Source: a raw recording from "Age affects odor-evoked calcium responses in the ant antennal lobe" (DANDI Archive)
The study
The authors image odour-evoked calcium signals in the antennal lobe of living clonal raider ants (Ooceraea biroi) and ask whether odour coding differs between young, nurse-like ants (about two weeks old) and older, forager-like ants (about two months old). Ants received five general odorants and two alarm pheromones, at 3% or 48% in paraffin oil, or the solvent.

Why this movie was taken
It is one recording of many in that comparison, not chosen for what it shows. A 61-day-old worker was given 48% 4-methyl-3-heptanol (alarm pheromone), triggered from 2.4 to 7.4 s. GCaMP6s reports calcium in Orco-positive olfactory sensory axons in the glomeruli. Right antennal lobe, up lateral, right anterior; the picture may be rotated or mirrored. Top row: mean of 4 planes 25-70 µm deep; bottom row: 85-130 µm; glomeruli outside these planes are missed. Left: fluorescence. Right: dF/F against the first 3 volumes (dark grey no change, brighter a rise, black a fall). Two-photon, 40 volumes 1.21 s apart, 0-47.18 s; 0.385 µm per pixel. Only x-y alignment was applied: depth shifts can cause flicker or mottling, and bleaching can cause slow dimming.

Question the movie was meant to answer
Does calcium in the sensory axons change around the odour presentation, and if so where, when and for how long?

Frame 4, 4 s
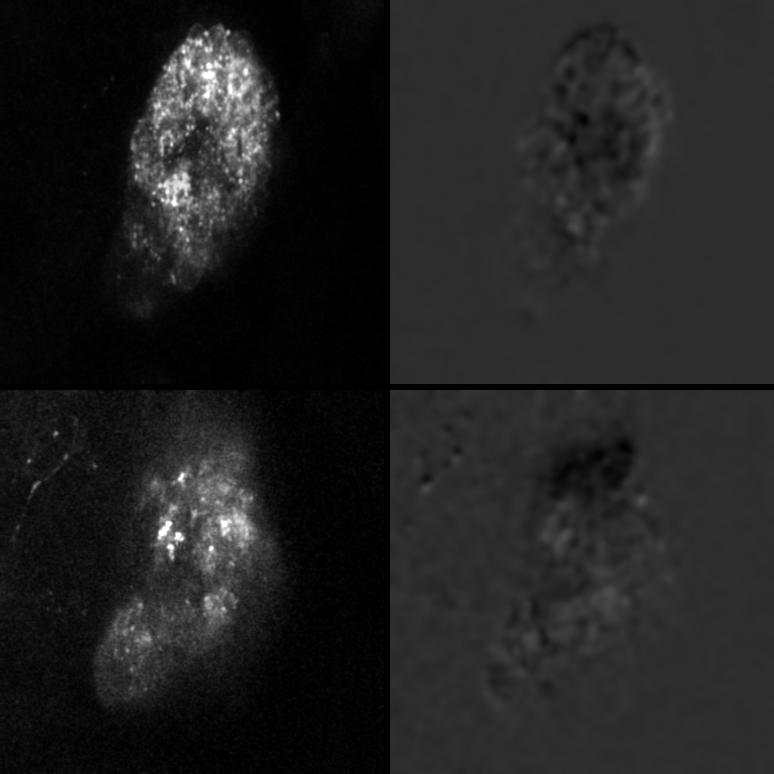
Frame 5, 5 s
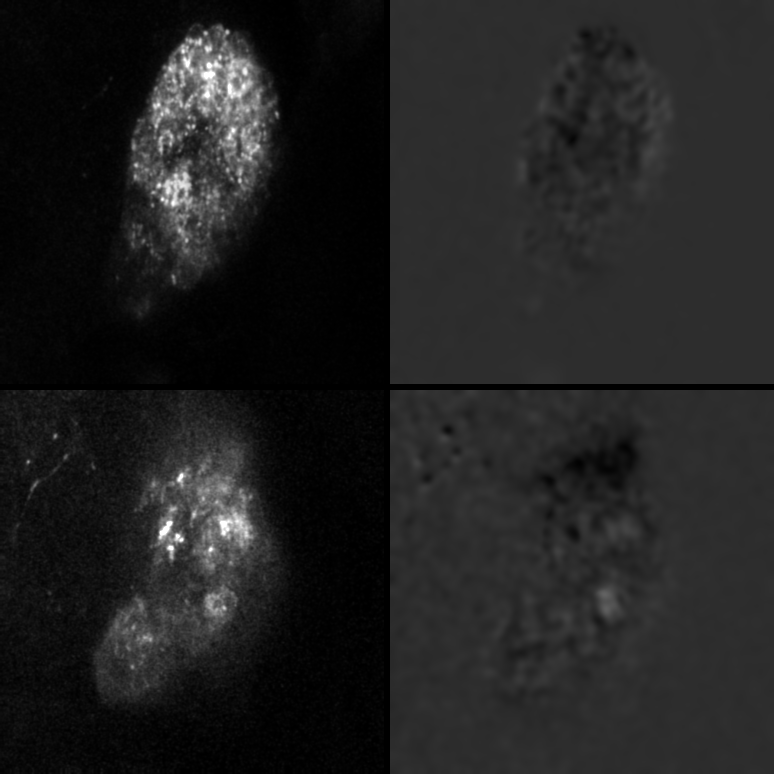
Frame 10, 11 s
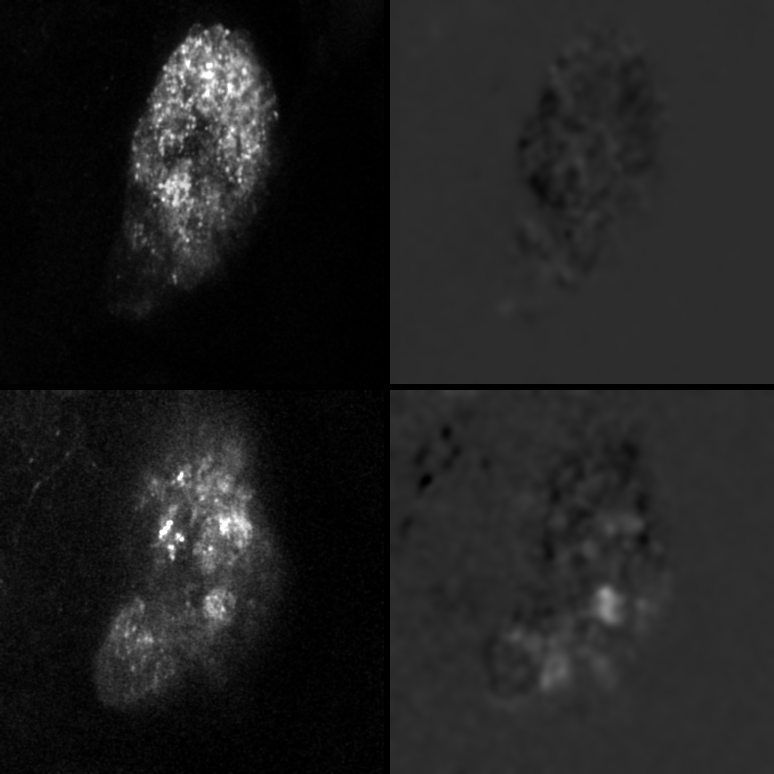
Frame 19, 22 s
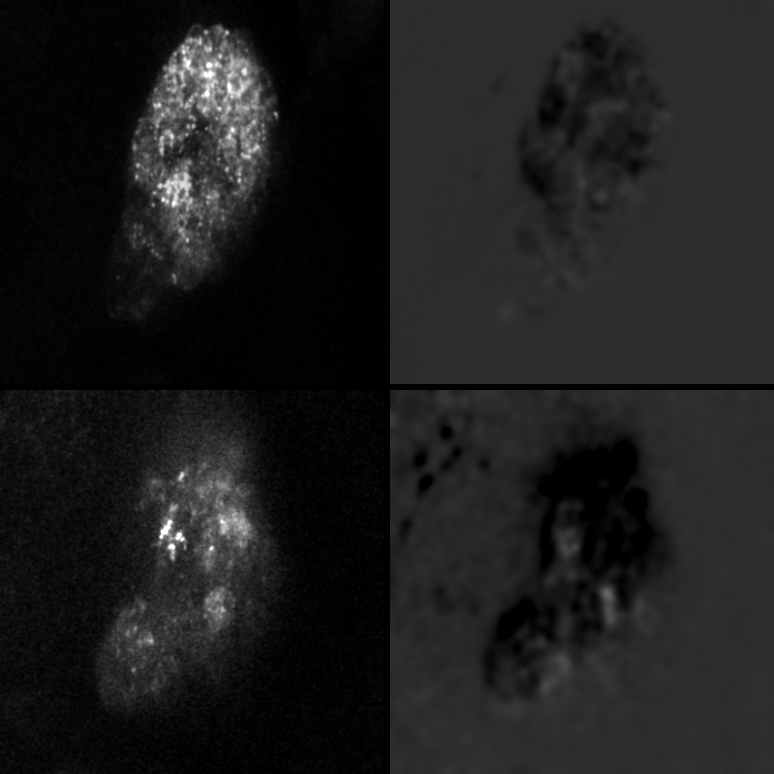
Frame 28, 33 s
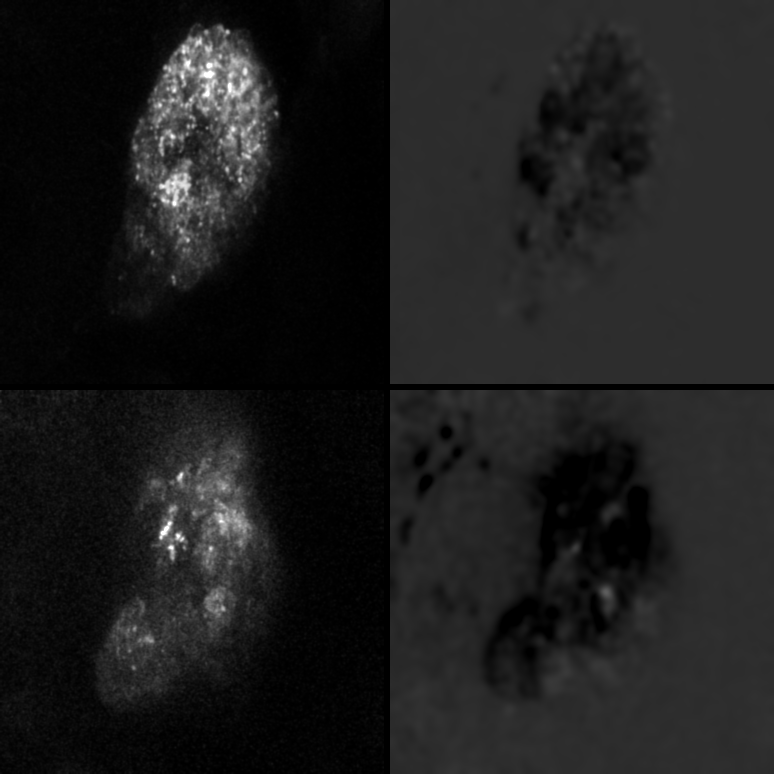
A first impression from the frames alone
Alarm-pheromone input to one deep cluster keeps building after the odour trigger ends and lasts for tens of seconds. Frames: the rise is absent at 2 s, compact at 5 s and strongest at about 13-15 s, although the trigger ended at 7.4 s. It is still detectable at 30-31 s in settled volumes. Onset, growth and peak all precede the large movements from 17 s, and the spot stays bright while the tissue around it collapses at 17-18 s. Established: GCaMP6s decay is slow, but decay alone cannot make a signal climb for 6-7 s. Inference: receptors keep being driven by lingering pheromone, or the neurons keep firing, perhaps a persistent alarm signal in the sensory input itself.

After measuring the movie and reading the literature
Alarm-scent response outlasts the odour trigger
In a 61-day-old ant, calcium in a few deep scent-input clusters rises during a 5-second alarm-odour puff, keeps climbing for about 7 seconds after the valve signal ends and lasts tens of seconds, but a similar slow response to a non-alarm odour in another ant argues against anything special to the alarm scent.

No solvent trial, odour measurement or spike recording was available, so the cause of this slow response is untested. What is seen is firm: sensory axons in a few deep glomerulus-like clusters raise calcium around the 4-methyl-3-heptanol puff, and the rise is late and long.

The brightest cluster starts at 3.6-4.8 s, is at +31% when the trigger ends and reaches +55% at 14.5 s. Its surround moves only -3 to +5%, lobe texture correlation stays at 0.87-0.96, and 98% of its pixels gain further after trigger end; 0 of 372 control regions climb as much. A looser control containing other foci and edges did, and the cluster's internal texture changes, so a minor depth component is possible. Three further foci respond, so this is not one cluster. After 16 s the brain shifts; settled frames give +38% at 19 s and +1 to +26% at 24-33 s, so the tail's length is rough.

It appears in 3 of 4 alcohol recordings, from 2 of 3 ants; the remaining ant shows none in these planes. In the same ant, isopropanol lifts the cluster no more than its surround.

The meaning is less exciting. The 1 ethylpyrazine recording, from a young ant, has a focus near zero at 7.3 s that then holds a plateau for tens of seconds, even with clipped pixels removed. A slow plateau is therefore not peculiar to the alarm pheromone. Isopropanol signals in the first ant peak at 7-10 s and fall away, so valve lag and indicator alone do not set the pace; odour or neurons matter. Inference: slow odour arrival and clearance, with ordinary slow receptor kinetics, is simplest. A delivery study reports such shapes for its least volatile compounds, though not for these odours. Continued receptor activity would look the same and remains open.

The authors' analysis already allows for it: baseline frames 1-5, peak frames 9-14, summed response frames 6-40, and captions describe plotted time courses for the alarm compounds. The persistence is not discussed in the text read. Fly sensory axons with calcium outlasting odour are known, though mostly shorter, and ant projection neurons can peak after the stimulus.

Four-plane averaging dilutes amplitudes and may merge glomeruli, but does not itself create a focal rise in stable surroundings.

Verdict: real, repeats in most but not all alcohol recordings, probably ordinary for this assay; an alarm-specific persistent signal is unlikely (about 3%).

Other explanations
1. Receptors or axons staying active after the odour has left: about 20%. For: 7 s climb is not decay alone; faster isopropanol signals in the same ant. Against: an odour tail predicts the same trace. Untested.
2. Alarm-specific persistent sensory signal: about 3%. For: 3 of 4 alcohol recordings. Against: 1 of 1 ethylpyrazine recording shows it too; 1 of 3 ants given the alcohol shows none.
3. Depth shift as cause of the 4-16 s rise: below 5%. Against: ring and lobe texture stable, 0 of 372 null ROIs climb as much, repeats. For: internal texture correlation falls to 0.53-0.83. After 16 s depth shift dominates raw values.
4. Bleaching or display scaling: about 1%; bleaching lowers signal and linearised fluorescence shows the rise.
5. Airflow or mechanical response: about 3%; design keeps flow constant. The isopropanol ROI did rise +6 to +23% raw at 5-17 s, but its ring rose +3 to +22% and unsaturated pixels only -2 to +6%. Solvent untested.

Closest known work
Nearest: PMC11265976 (opened): the same data, time courses plotted by caption, late analysis windows; what is left is only an explicit statement that the rise continues after trigger end and is shared with ethylpyrazine.
PMC5960692 (opened in passages): Drosophila ORN axons with on/off/prolonged responses outlasting PID-checked 10 s odours; same class of phenomenon, but most positive responses fall rapidly and return to baseline within the 20 s recording.
PMC2841603 (opened in passages): Camponotus fellah projection neurons; some maxima after stimulus end, return over seconds, sometimes prolonged tonic; second-order neurons, shorter.
PMC12758820 (opened in passages): odour-delivery kinetics, slow rise and decay for the least volatile odorants; different rig and odours.
PMC11449909: search abstract only; moth ORN coding of stimulus duration. The group's earlier 90-day-old study (ref. 18) was not found in the open collection.

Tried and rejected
Focus drift as sole cause of the 4-16 s rise: rejected, small contribution possible. Fixed assay lag as sole cause: rejected, isopropanol signals rise by 4.8-6 s and fall sooner. One-cluster description: rejected, at least four foci. Alarm specificity: not supported (1 of 1 ethylpyrazine recording). Display clipping: 0 of 437 pixels touched in the main cluster and in rec_16037200; in the same-ant repeat and ethylpyrazine movies clipped pixels were dropped, lowering peaks (to +33% and +67%) without removing the late climb. Averaging: each panel is the mean of 4 planes 15 um apart, so amplitudes are diluted and two stacked glomeruli can merge; averaging alone cannot make a focal rise in a stable surround, but axial shifts can mix planes. ROI positions were picked from the response maps, which favours peaks. Raw values in the collapsed frames around 17-18, 23, 28-29, 34 and 39 s set aside. The fall in neurites outside the lobe (patch to about -80%) was not pursued: drift, bleaching and inhibition not separated.

